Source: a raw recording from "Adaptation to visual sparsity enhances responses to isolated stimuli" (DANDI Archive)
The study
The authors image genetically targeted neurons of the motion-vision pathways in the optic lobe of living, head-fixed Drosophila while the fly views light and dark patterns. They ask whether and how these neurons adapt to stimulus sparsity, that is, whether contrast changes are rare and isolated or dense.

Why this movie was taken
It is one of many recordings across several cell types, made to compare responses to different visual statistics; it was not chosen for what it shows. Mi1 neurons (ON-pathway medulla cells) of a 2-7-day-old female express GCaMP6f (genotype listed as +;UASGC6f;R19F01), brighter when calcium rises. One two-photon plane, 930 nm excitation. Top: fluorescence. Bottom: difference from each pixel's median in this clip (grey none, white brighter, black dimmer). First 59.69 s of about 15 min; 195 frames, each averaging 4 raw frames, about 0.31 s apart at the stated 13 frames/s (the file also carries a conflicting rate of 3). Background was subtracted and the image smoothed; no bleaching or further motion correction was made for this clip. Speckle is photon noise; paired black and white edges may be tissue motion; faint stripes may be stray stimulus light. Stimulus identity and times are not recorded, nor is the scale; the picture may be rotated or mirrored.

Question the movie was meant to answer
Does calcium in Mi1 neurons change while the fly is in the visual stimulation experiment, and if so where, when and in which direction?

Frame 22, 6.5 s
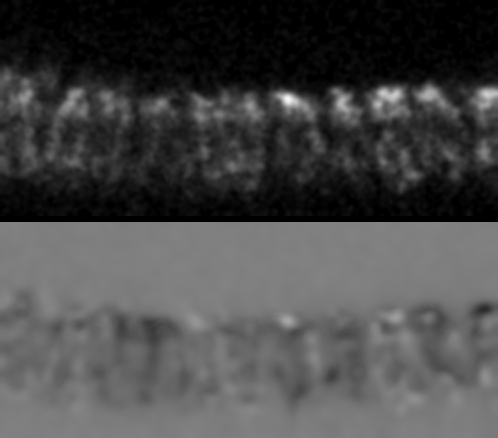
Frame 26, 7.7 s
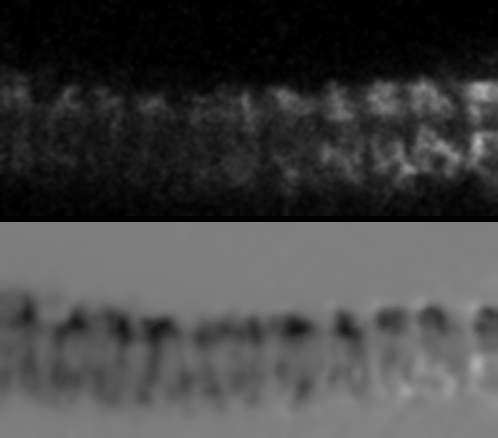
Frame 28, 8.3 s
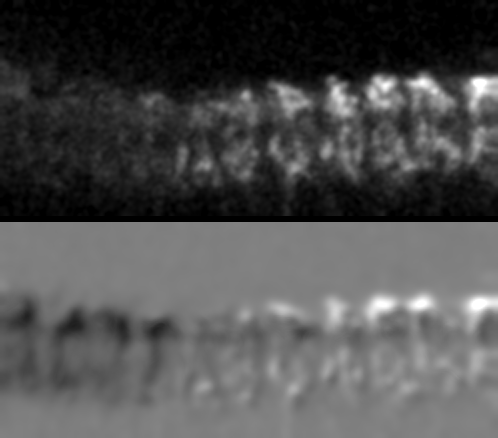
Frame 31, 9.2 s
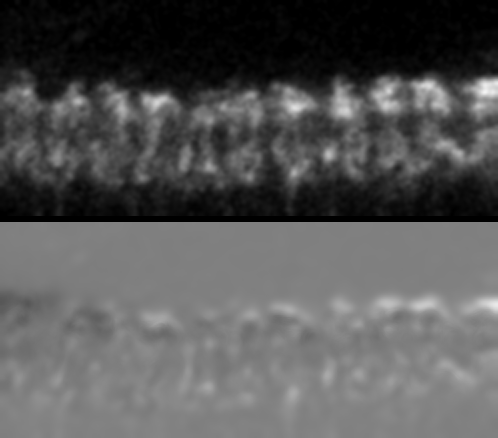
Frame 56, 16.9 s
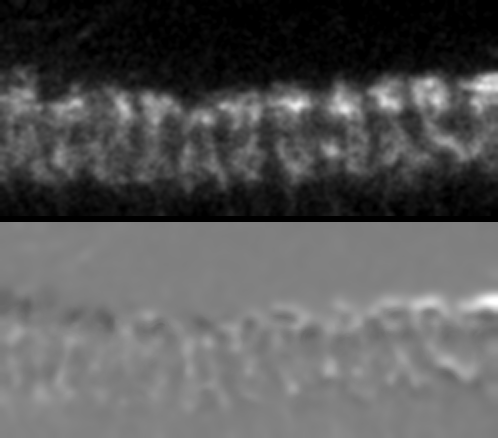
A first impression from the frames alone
A column-by-column calcium wave leaves Mi1 unresponsive to light: candidate spreading depolarisation. Seen: a rise begins while stray light is low, crosses the row in one direction in about 1.4 s, and leaves every column bright. Four further light pulses then have almost no effect, although earlier pulses moved the same arbors by nearly half their median. The tissue shifts outward with the wave. Established: spreading depolarisation in insect brains is a self-propagating ionic wave that silences responses for seconds to minutes, can involve swelling, and reverses. Inference: if columns lie several micrometres apart, eight columns per second is tens of micrometres per second, or millimetres per minute, which is its usual range. The scale is not recorded, so this match is provisional. A moving bright edge, or arousal with brain movement, remains possible.

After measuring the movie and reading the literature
A calcium wave silences fly visual neurons
In one of six recordings, a wave of calcium crossed a row of visual neurons in a living fly in just over a second and stayed high for 40 seconds while responses to light flashes disappeared and then returned, which resembles the "spreading depolarisation" known from insect brains, although only calcium was measured.

What cannot be tested comes first. There is no voltage, potassium, stimulus log or scale, and the rest of the recording is closed to us. The cause is therefore inferred, and the claim covers one event in one fly (1 of 6 movies).

What is seen is clear. Mi1 neurons start normally: flashes at about 4 and 6 s brighten all 16 strips of the row at once (lag 0.07 s or less). In the dark before the third flash, calcium begins to climb at the right end and the rise crosses the row in 1.3 s, reaching half-height in spatial order at 13 of 15 steps. All strips then stay high for 40 s; the longest such run in five other movies is 4.6 s.

Another Mi1 fly and an L3 fly share a schedule of flashes and later edges that this movie matches before the wave and again at 46 and 56 s. By that clock, four flashes fall in the plateau. At most 2 of 16 strips respond to any of them, and the four-flash average is within 6% of zero on the scale of flash 1, while the other Mi1 fly keeps responding. Responses return to 13 of 16 strips at 39 s and all 16 at 46 and 56 s. No edge occurs at 7-9 s in either other fly, so a visual edge is unlikely, but delivery in this fly is unlogged.

Several measurements count against the first reading. The tissue moves everywhere at 7.7 s, before the front arrives on the left, and does not thicken. The end is nearly synchronous. The left half of the rise overlaps flash 3. The other Mi1 fly also brightens slightly in the dark before flash 3, with staggered half-rises. The plateau is close to the highest signal in the clip, so small upward responses may be hidden.

Processing is unlikely to have made the wave. Averaging four raw frames blurs about 0.3 s, against a 1.3 s lag; I measured the fluorescence panel, not the median difference; background subtraction acts on the whole frame; movement was synchronous and the front was not. The one-minute excerpt does hide whether it recurs. One plane hides where it began.

Spreading depolarisation fits best: it travels at about 2 mm/min in locusts, lasts about a minute, silences and reverses, and reversible potassium surges are known in the fly brain. The speed match here assumes one repeat is one column. A seizure-like or other calcium wave remains possible. I found no published imaging of this in identified visual neurons, but the source paper could not be read.

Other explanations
1. Moving bright edge, then a steady bright field: about 0.07. For: this fly's 46-s edge response also runs right to left over part of the row; delivery at 9-45 s is inferred, not logged. Against: the shared clock. Two other flies show flashes from 4 s and edges near 27, 39, 46 and 55-57 s, none at 7.4-9 s; this fly matches at 4, 6, 8, 46 and 56 s. I withdraw my earlier argument that flash responses fade quickly: the flashes themselves last only about 1 s.
2. Other propagating activity (seizure-like discharge, glia- or modulator-driven calcium wave) without ionic collapse: about 0.25. Calcium alone cannot separate it.
3. Arousal or octopamine: about 0.07. For: brain movement at onset. Against: ordered front and loss of responses (general expectation is simultaneous change with responses kept).
4. Motion, focus or processing artefact: about 0.03; see full report.
5. Indicator near its ceiling: likely contributes to the missing upward responses. It does not remove the need for sustained high calcium, as strips stay at or above 0.78 of plateau through the dark phases, whereas before the wave the signal fell to about a third of the flash peak.
Unknown: about 0.08.

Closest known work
Nearest opened: PMC3236231 (passages): adult Drosophila brain, reversible potassium surges and negative DC shift under ouabain or anoxia. Same: species, brain, reversibility. Differs: provoked, electrodes, propagation of the ouabain surges not measurable there, no calcium or visual responses in passages read.
PMC2137934 (passages): locust ganglion, 1.9-2.4 mm/min, about 64 s, output fails and recovers. Differs: locust, provoked, electrodes.
PMC5579280 (passages): locust chill SD, about 1.8 mm/min. Differs: cooling, field potential.
PMC10683553 (passages): locust anoxic SD; says the fly brain generates SD reliably.
PMC4749298 (passages): GCaMP motor waves in larval nerve cord; different stage and meaning.
Not opened: Spong et al. 2016 on fly-brain SD, known from reference lists; PMC5013167, PMC5398573 and PMC6666049 could not be opened.
Left as new, if it is SD: a column-by-column calcium view in one identified visual cell type with loss and return of visual responses, in a single event.

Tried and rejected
Periodic 2-s regression in the plateau: amplitude 20.6 against 148.6 in the other Mi1 fly, residual SD 24. Swelling: not found. Travelling recovery: not found. Stray light as proof of flashes in the plateau: unusable, because the dark region brightens with the tissue. Frame-to-frame sideways alternation of about 3 px makes a striped kymograph and was not read as neural activity. Timing control in the other Mi1 fly was not clean: its flash 1 and flash 3 half-rises are staggered by 0.46 and 0.61 s (r about -0.85), some before flash 3; the clean synchronous control is this fly's own flashes 1 and 2.

